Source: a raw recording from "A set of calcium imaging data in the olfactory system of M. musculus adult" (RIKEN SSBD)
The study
In vivo two-photon GCaMP imaging of sensory neuron cell bodies, their axon terminals in glomeruli, and mitral/tufted (M/T) cells, comparing activity during nasal airflow and during odors at several dilutions.

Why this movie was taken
It is one trial of a concentration series with amyl acetate, ethyl hexanoate and blanks, collected to compare odors and dilutions. The odor here is amyl acetate 1:2700 (inferred from the file label). The mouse is alive and tracheotomized, with artificial sniffing, one cycle per 0.6 s (inferred). GCaMP3 reports calcium in M/T cells (dendrites in glomeruli, inferred). Both panels show the same 445 x 24 µm strip, 0.66 µm per pixel. Top: gray fluorescence, lightly smoothed. Bottom: dF/F against the mean of 48-53 s, 4 µm blur: black no change, red +30%, yellow +80%, white +150% or more, blue -25%, cyan -50%. 206 frames, 0.107 s apart, each the mean of 3 scans, cover 48.0-69.9 s of a 73 s recording. Stimulus times and sniff traces are not recorded; odor onset near 55 s is only inferred from other timing in the series, and the offset is unknown. Motion and bleaching are uncorrected, and detector offset is not subtracted.

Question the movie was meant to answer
Does fluorescence change along the strip during the trial and, if so, where, when, in which direction, and with any relation to the sniff cycle?

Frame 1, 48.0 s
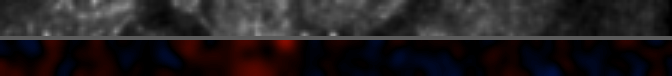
The strip probably crosses several olfactory bulb glomeruli, where mitral and tufted (M/T) cells spread their apical dendritic tufts to collect input. GCaMP3 in these cells shows bright, finely textured territories, which I take to be tufts, separated by darker gaps that are probably periglomerular cell bodies, vessels or unlabelled neuropil. From other work, each glomerulus receives axons from sensory neurons sharing one odorant receptor. Their glutamate depolarizes the tufts, calcium enters through glutamate receptors and voltage-gated channels, and periglomerular and short-axon cells restrain the output. Sensory neurons also respond to airflow itself, in about half of all glomeruli and with different strengths (PMC13116878), so artificial sniffing can drive M/T cells without odor. Dilute amyl acetate should therefore excite some glomeruli and perhaps suppress others, on top of any sniff-locked rhythm.

At 48.0 s, before the inferred odor onset, the network is at rest but probably not silent. Most territories sit within 1-2% of their baseline calcium. The bright territory just beyond the darkest gap stands about 5% above its 48-53 s mean, and up to about 15% in a small spot at its far edge. This could be airflow-driven or spontaneous activity in one glomerulus, but a single frame cannot separate it from noise or slight tissue movement.

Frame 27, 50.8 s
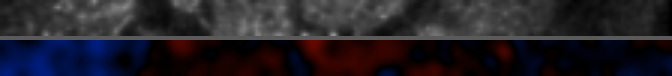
Before the inferred odor onset, the M/T network is already rhythmic, turning over about every 0.6 s, the inferred artificial sniff period. Tufts in the bright territory before the dark gap peak near 48.6, 49.3, 49.9 and 50.5 s, by 4-12% above their mean. Between peaks they fall a few percent below it, reaching about 8% low at 50.8 s.

The glomerulus just beyond the gap and its next neighbour swing by a similar 5-8% but earlier in the cycle, peaking near 48.5, 49.1, 49.7, 50.4 and 50.8 s, so the two sides are almost opposite. The phase flips sharply at the dark gap, and a territory farther along barely moves, at 1-2%. The tufts shift sideways by less than half a micrometre, with almost no shift at this pace, so lateral movement does not make the rhythm, although a change in depth cannot be measured here.

Airflow-driven sensory input that peaks at a different sniff phase in each glomerulus is the likeliest source. A blank trial from the series shows the same rhythm, so it needs no added odor.

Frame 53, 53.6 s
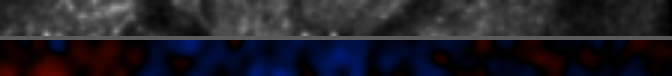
Before the inferred odor onset, the M/T network keeps the same 0.6 s beat with steady size and timing. Calcium in the bright tufts before the gap is highest near 51.1, 51.7, 52.3 and 52.9 s and lowest, by 8-10%, near 51.4, 52.1, 52.6 and 53.2 s. The glomerulus beyond the gap and the middle one peak at those low points, by 4-9%, and are 3-4% low at 53.6 s. The farther large territory still shows almost no beat.

Such regularity suits a pump-driven sniff better than spontaneous bursts, or the mouse's own breathing, which bypasses the nose after tracheotomy. In other work, tufted and mitral cells lock to different sniff phases even without odor (PMC7378796). The two sides may therefore differ in cell mix, in the timing of their sensory axons, or in the inhibition they receive; this movie does not separate these. The tufts before the gap also settle a few percent lower on average, too little to read as suppression. No odor response stands out yet.

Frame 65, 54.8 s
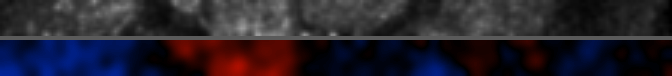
The M/T tufts of the glomerulus just beyond the dark gap have probably begun to respond to amyl acetate. Their calcium is about 5% low at 54.7 s and roughly 10-20% up by 54.8 s, across the whole territory and a small patch beside the gap, while the adjoining glomerulus stays flat or slightly low. A rise that stops at the glomerular border suggests shared excitation from sensory axons carrying one receptor type. Tilt would not easily pick out one territory, but this is a single time point close to an inferred onset, so it must persist.

Until then the network follows its 0.6 s beat: territories beyond the gap dip at 53.6-53.7 and 54.2 s, when tufts before it are near or slightly above baseline. The tufts before the gap then lose a peak. Calcium should rise near 54.7 s but stays about 5% low and is 10% low by 54.8 s. A blank trial keeps its beat there at this time, so brief inhibition from newly excited neighbours is plausible, though the dip is small and begins before their rise is visible.

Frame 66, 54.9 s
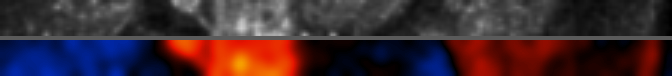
The M/T tufts of the glomerulus just beyond the dark gap are now clearly excited. In about 0.1 s their GCaMP3 signal has climbed from 10-20% to roughly 35-50% above baseline, and to about 65% in one spot. The same fine texture brightens in place, so calcium entry explains this better than tissue shift. The rise exceeds the earlier beat and still stops at the border with the flat or slightly low neighbour, strengthening the odor-response reading. Such speed suggests a synchronous sensory volley, probably from the first odor-laden sniff. The small patch beside the gap rises too, perhaps as part of this glomerulus or a separate one with similar tuning.

Past the flat neighbour, another territory rises as a whole to about 15%. This territory hardly followed the earlier beat, varying by no more than about 5%, so it is probably starting its own response, through sensory axons that act later or more weakly.

Tufts before the gap remain 10-15% low, slightly below their usual trough, so nothing yet links their dip firmly to this excitation.

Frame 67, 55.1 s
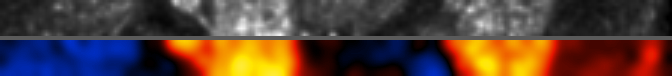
The odor has now recruited a second glomerulus. The M/T tufts past the flat neighbour jump from about 15% to 50-75% above baseline in 0.1 s. The first glomerulus is still climbing, to about 60-85%, but its increment is smaller, so the second has nearly caught up after starting roughly 0.1 s later. Its sensory axons may carry a receptor with lower affinity for amyl acetate, or come from neurons the odor reaches later. Inhibition within the glomerulus could also delay its M/T cells.

The glomerulus between the two remains near baseline, with a slightly low patch against the second one's border. Excitation thus stays within separate input territories instead of spreading through the neuropil. The farthest territory is only 10-15% up, with about 25-30% near its outer edge, so its response is uncertain. Tufts before the gap stay about 15% low, without clearly deepening as excitation doubles its territory, so lateral inhibition remains unproven.

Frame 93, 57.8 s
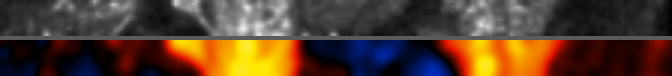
Both odor-driven glomeruli are strongly excited, but the second follows the sniffs far more closely. M/T tufts in the first climb almost without pause to about 140% above baseline by 55.5-56.0 s, with many reaching the 150% display limit, then decline to about 75% by 57.8 s with small ripples. Tufts in the second pulse every 0.6 s. They peak near 130% at 55.7 and 56.2 s, 115% at 56.8 s and 105% at 57.4 s, fall to 50-85% between, and are in a trough, near 60%, at 57.8 s. Each sniff probably brings the second a separate sensory volley, while drive to the first outlasts the cycle or its calcium signal nears saturation. Adaptation, terminal depression or inhibition could lower both envelopes. The patch beside the gap follows the first.

The middle glomerulus sinks 5-9% below baseline and nearly loses its rhythm, from swings of 6% to about 2%, and its low border patch also flattens. A blank trial shows neither loss, so drift or bleaching is unlikely. Inhibition is plausible, as neighbouring glomeruli can hyperpolarize M/T cells (PMC4801895).

The farthest territory pulses to 20-30%, but it rises similarly in the blank, perhaps with a change in airflow. Tufts before the gap soon leave their onset dip and keep their opposite rhythm, peaking near 19% at 56.0 s.

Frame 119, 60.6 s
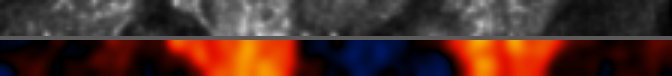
The odor-excited M/T tufts lose calcium slowly while sniff after sniff still re-excites them. In the second glomerulus the peaks step down from about 88% above baseline at 58.0 s to 84, 75, 67 and 66% at 60.4 s, with troughs falling from about 45 to 35%. The low value at 57.8 s was therefore one trough, and there is no sign of odor offset. The first declines from about 75% to a range of 45-65%, and its ripples grow, from about 60-65% down to 45% near 59.5 and 60.2 s. As the first leaves its maximum it may regain room to follow each sniff. The slow fall of both envelopes fits adapting sensory drive or building inhibition; GCaMP3 itself decays much faster.

Tufts before the gap move oppositely to the second glomerulus, about 6% low near 59.2 and 59.9 s and 7-9% high near 59.5 and 60.2 s. The farthest territory follows the second weakly, and as a blank trial has a similar rise there, it is not evidence for the odor.

The glomerulus between them stays 1-9% low with only a faint beat. A blank trial shows no such dip at this time, so mild sustained inhibition is more likely than drift or bleaching.

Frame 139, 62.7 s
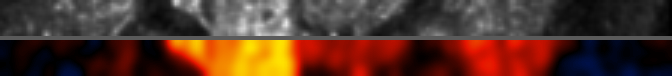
The M/T network changes state near 61.2-61.5 s, probably because odor delivery ends. The second glomerulus makes its last clear sniff pulse at 60.9 s, about 60% above baseline; the next is missing, and its calcium stays at 25-36% with little rhythm. The farthest territory falls 2-6% below baseline, and its rise in a blank trial ends at the same time, which points to the stimulus system.

The first glomerulus behaves differently. It falls to about 25% at 61.4 s, then pulses strongly to 62% at 61.6 s and 78% at 62.2 s, with troughs of 33-37% at 62.0 and 62.5 s. Its swing is about twice that of a second earlier and three times that before the odor. Residual odor in the nose, or M/T cells left more excitable, could make each sniff more effective.

The middle glomerulus ends its long dip and joins the rhythm: from 8% low at 61.4 s to 20% up at 61.7 s, 26% at 62.2 s and about 20% at 62.7 s, with lows of 2-7% between. The blank shows no comparable overshoot, so release from odor-driven inhibition, or a late sensory input, is likelier than a focus change. Tufts before the gap still peak near the troughs of the others, by 14-18%.

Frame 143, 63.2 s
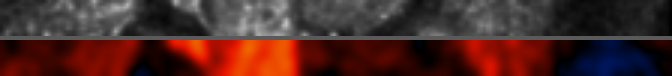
The M/T tufts go through another turn of the rhythm, and calcium in the middle glomerulus falls most of the way back to baseline. Tufts in the first glomerulus peak near 70-80% above baseline at 62.8-63.0 s, then drop to about 40% by 63.2 s. The middle tufts peak with them at 25-30% and fall to roughly 10%. The second glomerulus barely changes, easing from about 25 to 18%.

A pause in sniff-driven input can explain falls this quick. Purified GCaMP3 releases calcium at 5.3 per second at body temperature (PMC4630588), which halves its signal in about 0.13 s, so a drop over 0.3 s needs no movement. Tufts before the gap rise over the same time, from slightly low to about 12% up, continuing the nearly opposite phase they have kept since before the odor.

The trough comes 0.6 s after the one near 62.5 s, so no cycle has been skipped. The middle glomerulus remains above its earlier 8% dip even at this low point, which supports a real change in its state after the presumed odor offset.

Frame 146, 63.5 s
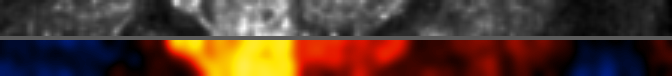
The next cycle drives the M/T tufts of the first glomerulus from about 40% back to 70-90% above baseline, and the middle glomerulus reaches about 25-35%, much as in its previous peak. The first is already near 55% at 63.3 s while the middle is still near 10%, then the middle jumps to about 25% within 0.1 s, filling its territory up to its borders. This suggests that sniff-driven input reaches the middle tufts slightly later, but in the preceding cycle the two rose almost together. One cycle sampled every 0.1 s cannot establish a lag.

The peak falls roughly 0.6 s after that of 62.8-63.0 s, matching the inferred sniff cycle. Tufts before the gap swing oppositely, from about 12% up to 4% low. This is probably their own sniff phase, although some change in focus is not excluded. The second glomerulus does not join, slipping from about 20 to 12%. Its odor-driven excitation appears to be waning separately, and with it the strong sniff locking it showed during the odor.

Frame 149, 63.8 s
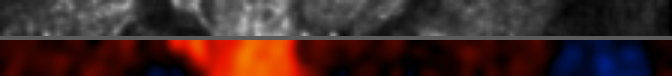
The M/T tufts enter the next trough of the rhythm, about 0.6 s after the one at 63.2 s, as expected if calcium falls between sniffs. In the first glomerulus calcium drops from 80% to about 43% above baseline, and the fall slows by the end. The floor is no lower than at 63.2 s, so excitation persists beneath the rhythm.

The middle tufts fall from about 30% to 7% in 0.3 s. GCaMP3 can follow this, given its half-time of roughly 0.13 s at body temperature (PMC4630588), so a pause in sensory drive is enough to explain it. Tufts before the gap again move oppositely, from 4% low to about 9% high, then level off from 63.7 to 63.8 s while the middle tufts keep falling. They run about 0.2 s behind the first glomerulus rather than exactly half a cycle, so they crest just before the others bottom out. Such a phase offset suits separate sniff timing better than one shared tilt.

The second glomerulus drifts down to about 6%, with its odor-driven excitation nearly gone.

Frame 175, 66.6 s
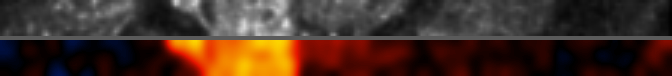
The M/T tufts of the first glomerulus stay excited about 11 s after inferred odor onset, their calcium cycling over a raised floor. They peak every 0.6 s, near 77-80% above baseline at 64.0 and 64.7 s and about 70% at 65.3, 65.8 and 66.5 s, with troughs of 35-42% between. They are just past a peak, near 60%, at 66.6 s. Sensory drive has probably outlasted that to the second glomerulus, which fades from about 7% to near baseline; receptor affinity, odor clearance or local inhibition could explain the difference.

The middle tufts follow this rhythm more weakly and in step, with peaks of 20-25% and troughs of 3-5%. Before the odor they swung by only about 6% either way around baseline, so their input or excitability is still changed. Tufts before the gap keep the same beat about 0.2 s behind, ranging from 9% low to 8% high. The tissue shows no matching lateral shift, so sniff-modulated input remains the best reading, without excluding small movement in depth.

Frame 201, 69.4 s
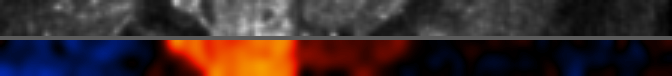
The M/T tufts of the first glomerulus stay excited over 14 s after inferred odor onset, now with a slowly sinking envelope. Their calcium peaks near 74% above baseline at 67.1 s, 68% at 67.7 and 68.3 s and 60% at 68.9 s, while the troughs slip from about 33-35% to 28%. At 69.4 s it is rising again, near 50%. Sensory drive is probably adapting or the odor clearing.

The middle tufts share the rhythm, with peaks of 17-20% and returns to near baseline. The second glomerulus sits within about 4% of baseline, so its excitation has ended, and its slight undershoot is too small to read as inhibition.

Tufts before the gap keep their offset phase, about 8-11% low near 67.0, 67.7, 68.3 and 68.8 s and near baseline between. Their mean is about 4% below baseline, but a blank trial drifts down by the same amount, so this is not an odor effect. The middle texture softens when its calcium is low, as expected when tufts dim against a steady background, so this alone does not show movement.

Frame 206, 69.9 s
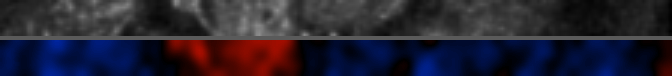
The M/T tufts of the first glomerulus complete one more excitation, then lose most of their remaining calcium signal. They peak at about 62% above baseline at 69.5 s, close to the previous peak, and fall to roughly 40% by 69.7 s and 10-20% by 69.9 s, the lowest since their odor response began. A trough was due near 69.9 s, but this one goes well below the 28-35% of the last few cycles.

The middle tufts follow, from about 18% up to 5% below baseline. Tufts before the gap peak near baseline at 69.7 s, then dip to about 8% low, which is their usual phase, slightly behind the others. However, the second and farthest territories also slip to 5-6% low at 69.9 s, so a small strip-wide dimming may deepen the fall. It would hardly explain a drop this large in one glomerulus. Sensory drive is probably weaker or late on this cycle, or ending; without another cycle, the recording cannot tell which.

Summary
In the olfactory bulb, M/T cells gather sensory axon input in glomeruli, where local interneurons limit it. From 48.0 to 54.7 s, GCaMP3 cycled every 0.60 s by 5-10% around baseline in most territories. Two tuft territories then responded. The first, just beyond the dark gap, rose at 54.8 s and reached about 140% above baseline by 55.5-56.0 s, with parts at the display limit. The second, past a quiet neighbour, jumped to about 60% at 55.1 s, then pulsed with each cycle, between 50-85% and 105-135% until 57.4 s. Both borders stayed sharp, as expected if each receives its own receptor-specific input.

Near 61.2-61.5 s the pattern switched, probably at odor offset. The second stopped pulsing and faded to about 6% at 63.8 s and near baseline by 66 s. The first pulsed more strongly, between about 30 and 80%, until it dropped to 10-20% at 69.9 s. The middle glomerulus, 1-9% low and almost without rhythm during the odor, then pulsed to 20-30%. Adaptation, inhibition or odor clearance could explain these differences, but the movie does not separate them.

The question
Largely answered. Fluorescence clearly changes with place and time: two territories brighten strongly from 54.8-55.1 s; both are still bright at 60.6 s, and mainly the first at 63.8 s. Neither brightens in a blank trial, and both do at 1:900 amyl acetate. The farthest territory's rise also appears in the blank, so it is not an amyl acetate response. Decreases are small. The middle glomerulus's dip recurs in the other odor trials but not in the blank, so inhibition is likelier than bleaching or drift. The late 4% drop before the gap occurs in the blank too.

A 0.60 s rhythm runs throughout the movie and in every trial examined. It matches the inferred artificial sniff and appears without odor, so airflow-driven input is its likely source. The tissue shifts laterally by less than half a micrometre, with almost none of it at this period. Without sniff or odor traces, the link to sniffing and the stimulus times remain inferred, and movement in depth is not excluded.

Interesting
1. The two responders exchange rhythms. During the odor the second swings by about 20% either side of its mean while the first ripples by only 4-10%; afterwards the second is nearly flat and the first swings by about 18%. Saturating drive in the first, residual odor or changed excitability could do this. The difference is firm and repeats at 1:900; its cause is open. Image sensory terminals and M/T tufts together with recorded odor timing.

2. The middle glomerulus loses most of its sniff rhythm during the odor and overshoots afterwards, in all four odor trials but not in the blank. Inhibition from active neighbours, then release, is the leading idea; a late sensory input is possible. Confidence is moderate. Block GABA receptors locally and image the sensory terminals.

3. Tufts before the gap cycle about 0.2 s behind the first glomerulus, almost opposite, before, during and after the odor. Tilt is an unlikely main cause. In the ethyl hexanoate trials these tufts are strongly excited and then lose their rhythm, while neighbours in the same strip keep theirs. A different sniff phase of input, cell mix or inhibition is probable. Confidence in a neural cause is moderate to high. Briefly stop nasal airflow while breathing continues through the tracheotomy, and image several depths.

